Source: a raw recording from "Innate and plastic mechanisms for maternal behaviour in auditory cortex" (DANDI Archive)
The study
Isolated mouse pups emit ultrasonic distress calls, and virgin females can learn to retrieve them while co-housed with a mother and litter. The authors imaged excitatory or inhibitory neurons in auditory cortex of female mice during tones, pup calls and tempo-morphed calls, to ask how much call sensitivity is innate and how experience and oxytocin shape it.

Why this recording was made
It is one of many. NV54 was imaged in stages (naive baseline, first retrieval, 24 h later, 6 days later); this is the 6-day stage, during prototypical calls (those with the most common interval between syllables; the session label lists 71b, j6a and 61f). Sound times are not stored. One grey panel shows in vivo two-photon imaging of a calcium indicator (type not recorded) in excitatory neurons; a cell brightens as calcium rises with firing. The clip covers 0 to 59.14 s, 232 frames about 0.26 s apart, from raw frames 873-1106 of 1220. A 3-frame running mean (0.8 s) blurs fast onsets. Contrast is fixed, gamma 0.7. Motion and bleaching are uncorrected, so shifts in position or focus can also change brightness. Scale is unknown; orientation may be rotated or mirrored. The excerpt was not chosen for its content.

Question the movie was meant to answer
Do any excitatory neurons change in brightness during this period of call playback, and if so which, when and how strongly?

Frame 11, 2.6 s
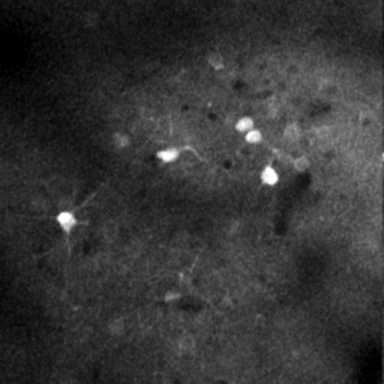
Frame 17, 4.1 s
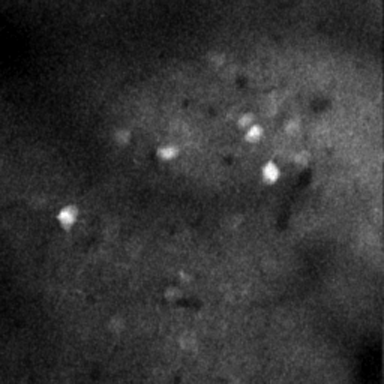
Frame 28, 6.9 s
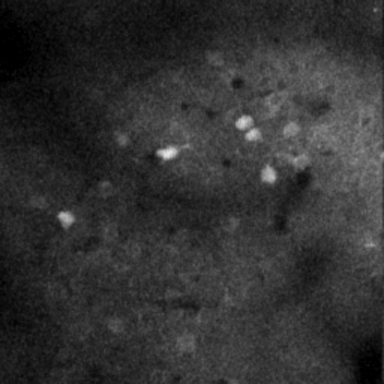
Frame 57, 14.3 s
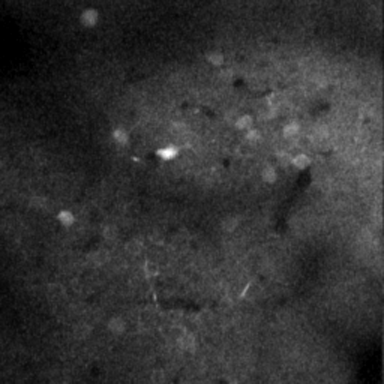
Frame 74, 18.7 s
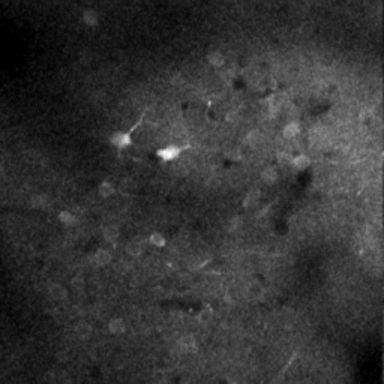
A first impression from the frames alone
The round neuron's four bursts are spaced by near multiples of about 10 s. Seen: onsets noted near 2.0, 22.8, 32.8 and 53.5 s give intervals of about 20.8, 10.0 and 20.7 s, so a grid of roughly 10.3 s fits all four with two empty slots (near 12 and 43 s). The touching compact neuron brightens near 13 s and the uppermost neuron bursts at 42.8-43.5 s, close to those slots. Known: playback experiments commonly present sounds at a regular interval, but the interval here is not given. Inference: the cell may respond unreliably to a periodic sound, which would be a way to recover call evidence without stored sound times. An internal slow rhythm or chance is also possible. The period was noticed after the fact and rests on only three intervals. Other cells do not obviously share the grid.

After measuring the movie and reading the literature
One neuron keeps time with an unlogged sound schedule
One neuron in a mouse's hearing cortex lights up on a 10.24-second grid, answering two slots of each three-slot cycle and skipping the third; what looks like the same neuron does this in three of three separate sessions, so it is very probably following the pup-call playback, although no sound log exists to prove it.

First, what could not be tested: no sound times exist, the source paper could not be opened, and frames outside the clip were unavailable. Playback as the cause is therefore inferred.

The first reader saw a round neuron fire four bursts spaced by multiples of about 10 s and guessed at a periodic sound answered unreliably. The spacing is real: 4 of 4 onsets fit a 40-frame (10.24 s) grid within half a frame, with or without drift correction, and the brightening is confined to the soma and its dendrite. This movie alone proves little (p 0.011-0.016 after a period search, before correcting for choice of cell).

Two things strengthen it. First, the quiet slots are the second and fifth of six, so the cell follows a 120-frame cycle and skips one slot in three. The session label names three calls, and recording lengths of 20 + 30x40 and 20 + 40x40 frames fit ten repeats of three or four sounds (arithmetic, not a documented protocol).

Second, I matched the neuron in two other sessions from vessels and neighbours with the cell masked. Its raw-frame onsets were 884.5, 963.5, 1003.5, 1083.5 at first retrieval, against 882.5, 963.5, 1002.5, 1083.5 six days after, and 603.5, 642.5, 723.5, 765.5 at 24 h: 12 of 12 within two frames of 3.5 or 43.5 modulo 120. With windows set from the main movie alone, 7 of 8 held-out onsets fell within two frames and 8 of 8 within three; rigid-shift p was 0.017-0.042 per session. Five of five measured third slots had no burst; eleven of eleven others did respond. Scanning all 40 phases, sites confined to one phase clustered near this one in all three NV54 movies, and a second site also kept it.

Against: the population does not lock; among hand-marked other cells 5 of 32 onsets fall on the grid, 4 expected; in other mice only 1 of 3 movies has a locked cell, with two bursts; the fourth 24-h onset is weak.

The best reading is a stimulus-locked, selective neuron (about 93%). A rhythm would not restart in phase with the scan, and a running mean or excerpt cannot make a 40-frame period. 'Unreliable' is wrong within these clips. Whether slots are particular calls, in the same order each session, is untested; a blank slot is possible. The claim covers one neuron in one mouse. Stable responses to complex sounds across days are known (PMC9347310). What is left is this neuron's kept preference across maternal learning, and a candidate playback clock for recordings lacking sound times.

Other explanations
1. Chance, period noticed afterwards: tenable from main alone (p 0.011-0.016 before cell choice). Against: same raw-frame phase and on/on/off order in 2 of 2 held-out sessions. About 2%.
2. Intrinsic rhythm near 0.1 Hz: does not predict the same phase from scan start in three sessions or a missing third beat. About 1%.
3. A non-sound event tied to the scan (equipment noise, valve, movement): would have to differ by slot. Not directly tested, as behaviour and sound were not stored. About 3%.
4. Image artefact or processing: under 1%. Onsets survive without registration, brightening is local, and no frames repeat (smallest difference 3.39 grey levels). The 3-frame running mean and excerpting cannot create a 40-frame period.
5. The skipped slot is a blank trial or a differently timed sound, rather than a non-preferred call: not excluded, perhaps 20% within the stimulus account.
6. The matched cells are different neurons: about 5%, given landmarks and a similar dendrite.

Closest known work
PMC9347310 (opened), the nearest: the same excitatory auditory-cortex neurons imaged across days; about 12% of responses to complex sounds (66 of 543) changed significantly between days. Same: stable single-neuron responses to natural sounds. Differs: generic sounds, pseudorandom order, no maternal learning, known sound times. Left as new: one tracked neuron keeping its slot preference across first retrieval, 24 h and 6 days, and a playback clock read from the images.
PMC5830453 (opened): neurons tagged by pup calls in mothers respond more to pup calls, and neurons respond similarly to different pup calls. Differs: electrical recording under anaesthesia; our cell separates one slot from two.
PMC11538960 (opened): layer 2/3 imaging of syllable responses, 10 repeats, 5 s spacing, random order, young mice; no tracking read.
PMC8387235 (opened): co-housed virgins, tetrodes and fibre photometry, six played-back calls every 24 h; no single-cell imaging in the passages read.
PMC13321355 (opened): brain-wide pup-call responses and maternal experience; cites the source paper.
PMC7677212 (source, not readable).

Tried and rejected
Population locking at 40 frames: none in main (R=0.03, p=0.95), rec_15981099 (p=0.83) or rec_15981205 (p=0.57). Nominal p of 0.03, below 0.001 and 0.015 in the other three came with mean phases (36.7, 26.1, 11.5) that disagree and a null ignoring synchrony, so not used. Onset counts at 1.5-5.5 modulo 40 over all detected sites: 14 (8.6 expected), 13 (8.2) and 8 (7.1) in the NV54 movies, but 2 (6.2), 1 (5.1) and 10 (8.9) elsewhere, so NV36 is below expectation. Lag 120 is the top lag of the three NV54 movies combined (round cell removed from main only), but peaks at 134 and 156 are nearly as high. Several per-cell lag-120 hits had undefined correlations and were discarded. My earlier window centres (3.5 and 43.5) were set after seeing all sessions; a check repeats the test with centres from main alone, and at 1 frame half-width only 3/4 onsets per session fall inside. The fourth 24-h onset is weak: 765.5 in one measurement, 763.5 without registration, undetected at stricter thresholds. Site x275,y149 lies beside the round cell's dendrite and was not counted as independent. Raw frames outside each clip were unavailable.

